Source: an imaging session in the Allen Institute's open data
# One picture in eight lifts most inhibitory cells of upper visual cortex onto a plateau

A mouse watched eight photographs, all equal in the rules of its task. The inhibitory neurons in one patch of its primary visual cortex did not treat them as equal. Whenever one particular picture was being repeated, two thirds of these cells climbed to a raised calcium level and stayed there, through the blank gaps between flashes, until the picture changed. The same cells rose when the mouse ran. They rose again at the end of the hour, when the pictures stopped and the animal sat still.

A picture, a movement and an absence thus recruited overlapping sets of interneurons, most strongly in upper layer 2/3. On top of this slow signal rode a fast one, which reported each flash and each change of picture whether or not the mouse acted on it. Everything measured here comes from one session in one animal.

## The circuit and the experiment

Cortical inhibition is known to be divided among a few families of cells. Parvalbumin (PV) cells inhibit the bodies of excitatory neurons, and somatostatin (SST) cells inhibit their dendrites. VIP cells, common in upper layer 2/3, mainly inhibit SST cells and are inhibited by them in return. Layer 1 has interneurons of its own that receive long-range input. In this six-month-old female, all the families carried the calcium indicator jGCaMP8s. They could not be told apart, so any family named below is a guess.

A two-photon microscope followed 765 cell bodies about 9.5 times a second, in eight planes from 41 to 337 µm deep under one 400 µm patch of cortex. Activity is given as fluorescence in percent above each cell's baseline, and differences as percentage points. The "step" is the quick rise at a flash. The "level" is where fluorescence stands, measured at the end of the gap unless stated otherwise.

The mouse, head-fixed on a wheel, was at the stage of training that introduces natural pictures. One picture flashed for a quarter of a second, every three quarters of a second, for a block of repeats. Then another took over, and a prompt lick earned water. The mouse caught 105 of 185 changes (57%), typically in 0.49 s; six more changes came with free water. It also licked at 19% of comparable repeats, and started a bout of licking about every five seconds. It had grasped the rule but guessed often. It ran for only 5% of the time. No pupil or eye measurements were available.

## 1. One picture holds two thirds of the interneurons at a raised level

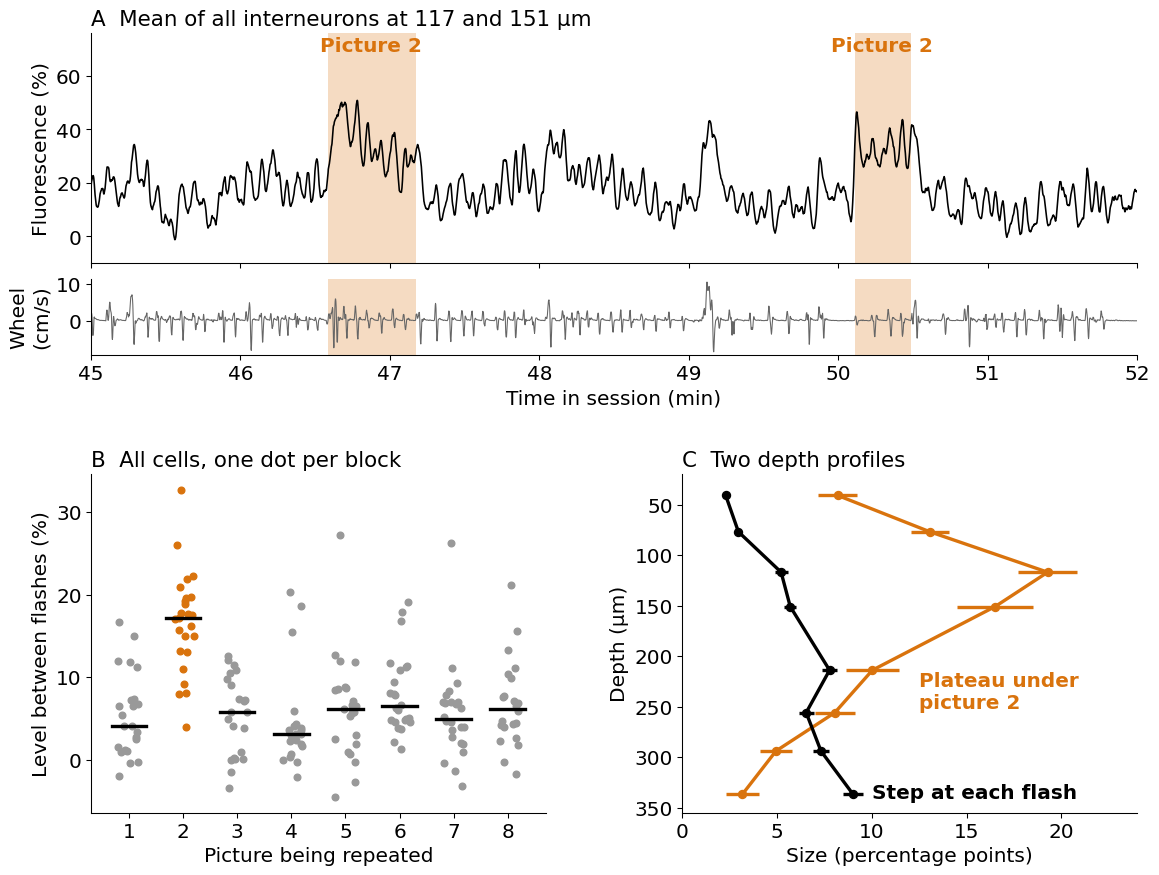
Under seven of the pictures, the population settled between flashes at 5 to 8% above baseline, 6% on average. Under the remaining one, here called picture 2, it settled at 17% (panels A and B). Of the 765 cells, 513 (67%) were reliably raised. Of that picture's 25 blocks, 24 lay above the other pictures' median. None of 10,000 reshufflings of the blocks gave any picture so large a lead. It was the same size in the two halves of the hour, and 99% of the cells raised in the first half were also higher in the second.

The raised cells reached their plateau with the very first flash. Other new pictures also lifted them, but only for a few flashes. In the five picture 2 blocks that lasted over 30 s, they still stood at about 25%, against 9% late in other blocks. After the picture was replaced, about half the excess remained 3.5 s later, though much less after rewarded changes. Yet the step at each repeat was ordinary: 6.1 points, within the range of 4.6 to 7.9 for the other pictures.

Running and licking do not explain it. These levels were measured away from both, and the mouse moved more slowly under picture 2 than it did on average. Allowing for recent movement, licks, rewards and time in the session left 9.9 of the 10.6 points. The plateau followed missed changes as well as rewarded ones. Nor is it just glow from the surrounding mesh of fibres, the neuropil. Cell bodies rose twice as much as their surroundings, and 415 cells stayed raised when the whole surrounding signal was subtracted.

The probable cause is a sustained rise in these cells' mean firing, smoothed by slow clearance of calcium. Whether the extra spikes fall in the gaps or around the flashes is not settled. The plateau had no evident consequence for the task. The mouse caught 15 of 24 changes to picture 2 and 16 of 24 changes away from it, close to its usual rate.

## 2. The plateau and the flash response favour different depths

The plateau was 8 points in the top plane, in layer 1. It peaked at 19 points at 117 µm and fell to 3 points at 337 µm (panel C). It involved 78% of cells in the upper four planes and 43% in the deepest two.

The flash step ran the other way, from 2.3 points in the top plane to 9.0 in the deepest. It began about 45 ms after the picture appeared and reached half height at about 95 ms. Some of this gradient belongs to the neuropil, which shares it. With the surroundings fully subtracted, the step was still about three times weaker in the top two planes than below them.

Flashes excited 94% of cells, or 76% under that harsher subtraction. Only 2% (or 7%) were suppressed. At most 2% responded more after a picture vanished than while it was on.

The two profiles fit known anatomy. Thalamic input arrives mainly in layer 4 and lower layer 3, where it quickly recruits inhibition. VIP cells are concentrated about where the plateau peaked. But no single family is likely to make up four fifths of the interneurons at that depth, so the plateau probably spans several.

The scarcity of suppressed cells is notable. In well-trained mice, familiar pictures suppress VIP cells, whereas novel pictures drive them (Garrett and colleagues, eLife, 2020). This circuit looks more like the novel case, although VIP cells are a minority of interneurons and this mouse's earlier exposure is unknown.

## 3. A small, deeper group goes the other way

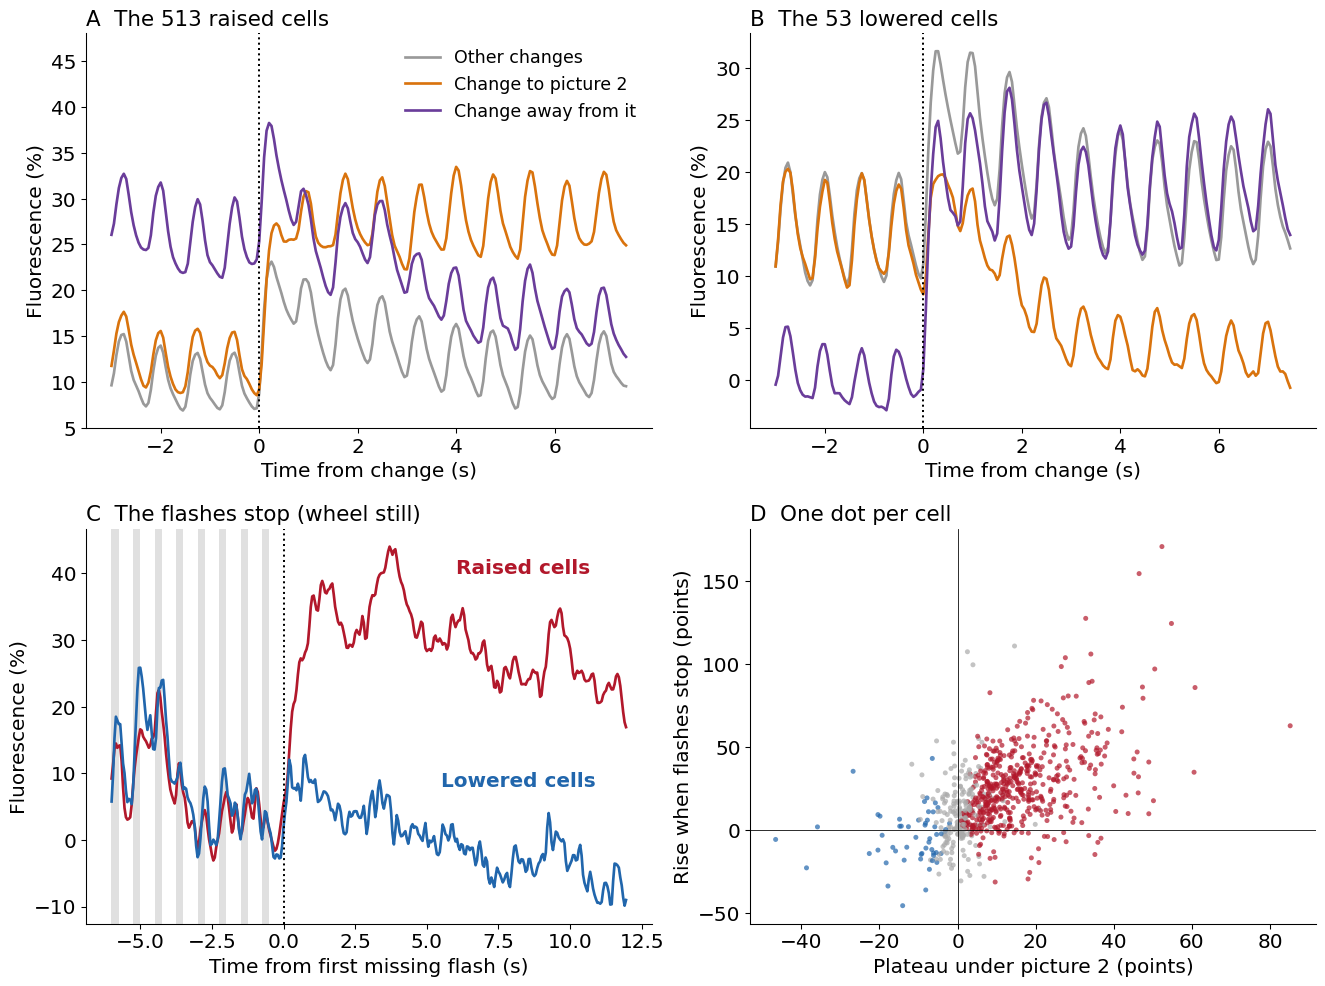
While most cells climbed under picture 2 (panel A), 53 cells, or 7%, sank (panel B). Three quarters of them lay deeper than 200 µm, and none was in the top plane. They responded strongly to most pictures, with steps of 6 to 11 points, but gave picture 2 only 4.4. Their level fell over its first few flashes. When it was replaced they responded at once and had caught up by the third flash. Cells identified as lowered in the first half of the session were 11 points down in the second.

The two groups also differed during running. Running lifted 80% of all interneurons, by a population mean of 21 points, in line with reports that it excites VIP, SST and PV cells alike during visual stimulation (Pakan and colleagues, eLife, 2016). The raised cells gained 25 points and the lowered cells only 6. Across cells, the response to running predicted the size of the plateau, with a rank correlation of 0.57.

One possible mechanism is release from inhibition. SST cells prefer strong, high-contrast stimuli and VIP cells prefer weak ones, and their mutual inhibition is thought to set cortical gain (Millman and colleagues, eLife, 2020). If picture 2 failed to drive SST-like cells in this patch, the many interneurons they normally restrain would be released. Its local contrast is unknown, but its ordinary step suggests it was not simply faint.

A simple seesaw does not fit, because two other pictures lowered the deeper group almost as far and produced no plateau. The lowered cells stood at −1% under picture 2, 2 to 3% under those two, and 10 to 15% under the remaining five. The raised cells ran in the opposite order, but very unevenly: 24%, then only 7 to 8%, then 1 to 5%. With the picture held constant, the two groups even fluctuated together (correlation 0.46, or 0.2 with the neuropil fully subtracted). The lowered cells also form the tail of a continuous distribution, with no gap marking them off as a type.

## 4. When the pictures stop, the plateau cells surge

After an hour of unbroken rhythm the flashes ended, and imaging continued for 20 s. For the first 12 s the wheel was motionless and the mouse did not lick.

The raised cells shot up within a second of the first missing flash (panel C). Over the next five seconds they averaged 28 points above their preceding level, and 93% of them rose. That narrowly exceeded every comparable rise during the task when the mouse was not running. The lowered cells, already low under the last picture, did not join in. Nor did they drop first, as release would predict.

Cell by cell, the surge resembled the plateau (panel D; rank correlation 0.56), and resembled the response to running almost as well (0.48). Spontaneous fluctuations matched the plateau that closely less than 1% of the time. The resemblance survived, at 0.39, after allowing for each cell's depth, variability and response to running. The patterns of the other seven pictures bore little resemblance to this rise (0.2 at most).

VIP cells are known to ramp up when an expected flash of a familiar picture is omitted (Garrett and colleagues, 2020), and the surge may be a prolonged form of that response, shared by many more cells. A blank screen alone seems not to be enough: during a few still seconds before the task, the same cells sat near baseline. The surge may therefore need a history of stimulation, as a rebound or a broken expectation would.

It happened only once, half a minute after a bout of running, and a silent jolt of arousal could have caused it. Arousal is also the main surviving rival for the plateau itself: picture 2 might alert the animal, or move its eyes, without moving its feet or tongue.

## 5. A few dozen interneurons name the picture, and their calcium holds a trace of the last one

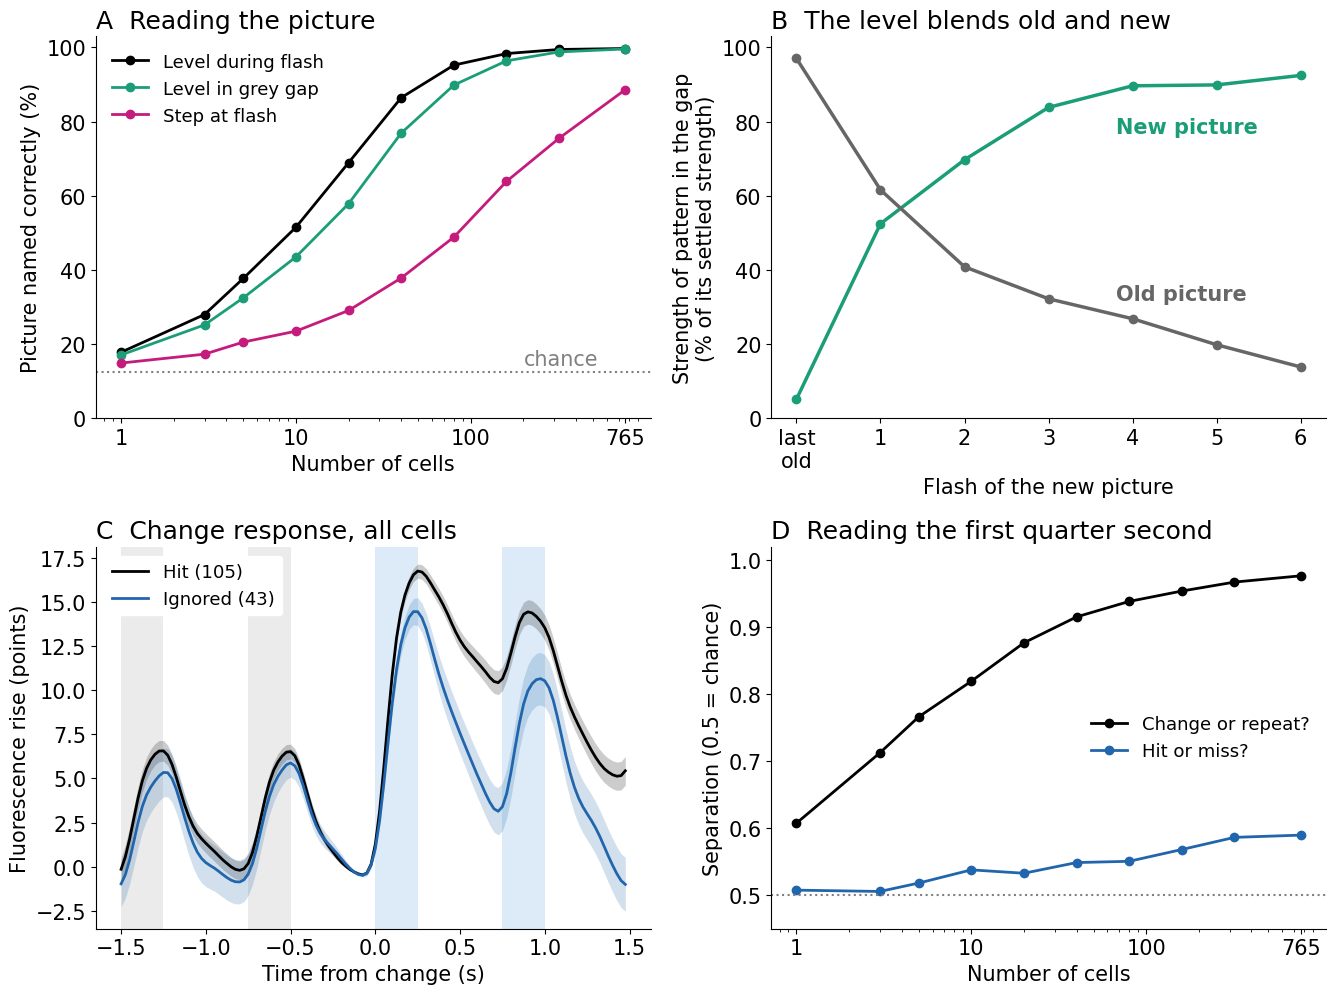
Picture 2 was the extreme case of something general. Three quarters of the cells responded differently to different pictures, and every picture left its own pattern of levels. In data not used to fit the readout, 10 random cells identified a repeating picture on 51% of single flashes, where chance is 12.5%. Forty cells reached about 86%, 80 cells 94%, and the whole population 99.7% (panel A).

The grey gap was almost as informative. With nothing on the screen, 80 cells identified the picture 89% of the time and all cells 99.5%. Subtracting the whole neuropil signal did not reduce this. The step alone was a poorer guide, giving 50% with 80 cells and 88% with all.

These preferences belonged to individual cells. Beyond the bias common to a whole plane, cells lying within 50 µm sideways of each other in nearby planes had almost unrelated preferences (correlation 0.04). The neuropil around those same cells was much more alike (0.51). Individual interneurons probably draw on their own selection of inputs, while the mesh around them averages over a coarse map of the scene.

At a change, the step named the new picture at its first flash 95% of the time. The level after that flash was a blend, holding the old pattern at about 60% of its settled strength and the new at about 50% (panel B). A readout fitted to repeats still named the old picture 74% of the time, but readouts fitted to first flashes recovered either picture about four times in five. About 3.5 s after a change, the previous picture could still be picked from the seven candidates 53% of the time. The trace lasted longer in the upper four planes, where 28% of readings still named the old picture after two flashes, against 10% in the lower four.

It is tempting to call this the memory that the task requires. The simpler explanation is that calcium in these cell bodies sums the last few seconds of firing. Their spikes need not pass it on.

## 6. The cells register the changes that the mouse misses

A new picture evoked 2.5 times the response of the same picture repeated: 12.5 against 5.0 points in the first quarter second (panel C). The boost was reliable in 88% of cells and reversed in almost none. It was about threefold in the top planes and twofold in the deepest. Twenty cells separated changes from repeats with a score of 0.88, on a scale where 0.5 is chance and 1 is perfect. All cells together reached 0.97 (panel D).

This early signal depended little on what the mouse did. It was 13.0 points on hits and 11.5 on the 43 changes that drew no lick for over two seconds, a small and marginally reliable difference. The two parted later, as the mouse licked (11 against 4 points late in the gap). At a threshold that mistook 5% of repeats for changes, the early response flagged 93% of the changes the mouse caught and 85% of those it missed. It barely separated hits from misses (0.58). In the last ten minutes the hit rate collapsed from 69% to 22%, while the change response held steady, at 12.4 points before and 12.9 during the collapse.

The levels just before a change did predict the outcome, with a score of 0.75. The mouse's success on neighbouring trials predicted it as well (0.78), so this probably reflects slow swings in engagement. Many misses were also simply slow: 31 of the 80 drew a lick just after the deadline.

The likely source of the change signal is adaptation. Repeated inputs weaken, and a new picture arrives through fresh ones. A model built on depressing synapses resembles both cortical activity and mouse errors in this task (Hu and colleagues, PLoS Computational Biology, 2021). Most misses probably arose downstream, although the excitatory cells that carry the signal onward were not seen.

## 7. Each guess probably jolts the brain, then briefly lifts the cells that running excites

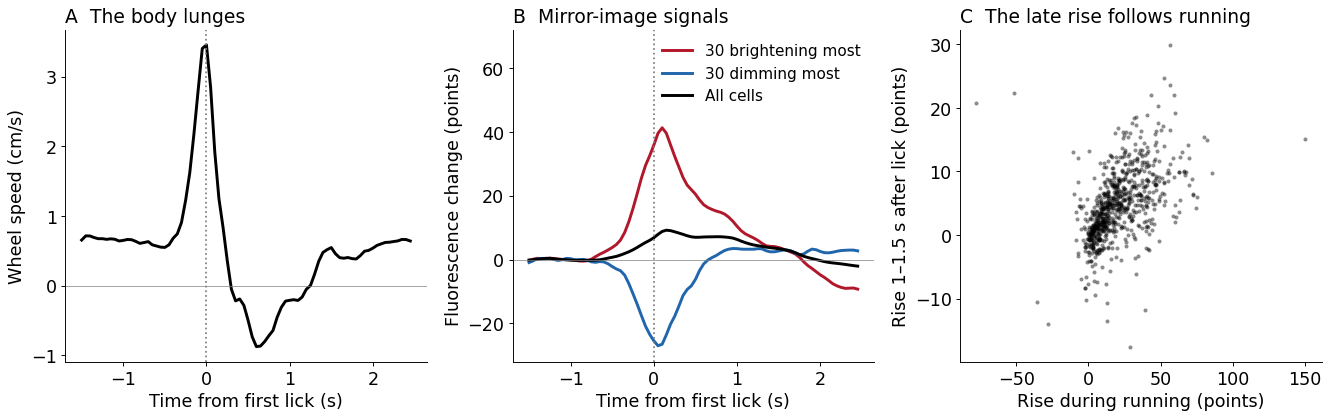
This mouse licked with its whole body. Across 410 bouts of licking away from any change, the wheel lurched forward, peaked at the first lick and then rolled back (panel A). At that instant 85 cells dimmed, 64 of them deeper than 200 µm, while most others brightened. The 30 most extreme cells on each side moved by −27 and +41 points (panel B).

These extremes look like opposing lick-excited and lick-inhibited populations, but are probably mostly an artefact. The two signals peaked within about 50 ms of each other, and the dimming lasted only half a second. In the deepest planes, the same pattern of brightening and dimming also appeared in frame-to-frame jitter. That is what a brain shifting slightly through the focal plane would produce. Repeats that drew a false lick had larger steps than those that did not (6.3 against 4.7 points). Because the lunge starts so early, neither this nor the small advantage of hits can safely be called a decision signal.

A broader rise began with the lunge and outlasted it, fading by 2 s. Between 1 and 1.5 s after the first lick, 71% of cells were elevated, and the population stood 5 points higher than at matched moments without licking. This late rise was largest in the cells that running excites (panel C; rank correlation 0.62, against 0.25 at the moment of the lick). Each guess probably delivers a small dose of the same movement and arousal input that running supplies.

## What this suggests about the circuit

In this mouse, the inhibitory population carried two signals. A fast one, weakest near the surface, followed each flash and more than doubled at a change, largely regardless of the animal's response. A slow one, strongest in upper layer 2/3, rose with movement, with the end of stimulation and with one particular picture. That picture shifted the population by half as much as running did, so the slow background of interneuron activity cannot be read from movement alone.

Why this picture is special remains a guess. Release from deeper, perhaps SST, cells may contribute but seems insufficient, so picture 2 may also supply excitation. If the cause is local, a patch of cortex viewing another part of the scene should have a different special picture. If the same picture lifts every patch and widens the pupil, arousal is the better explanation.

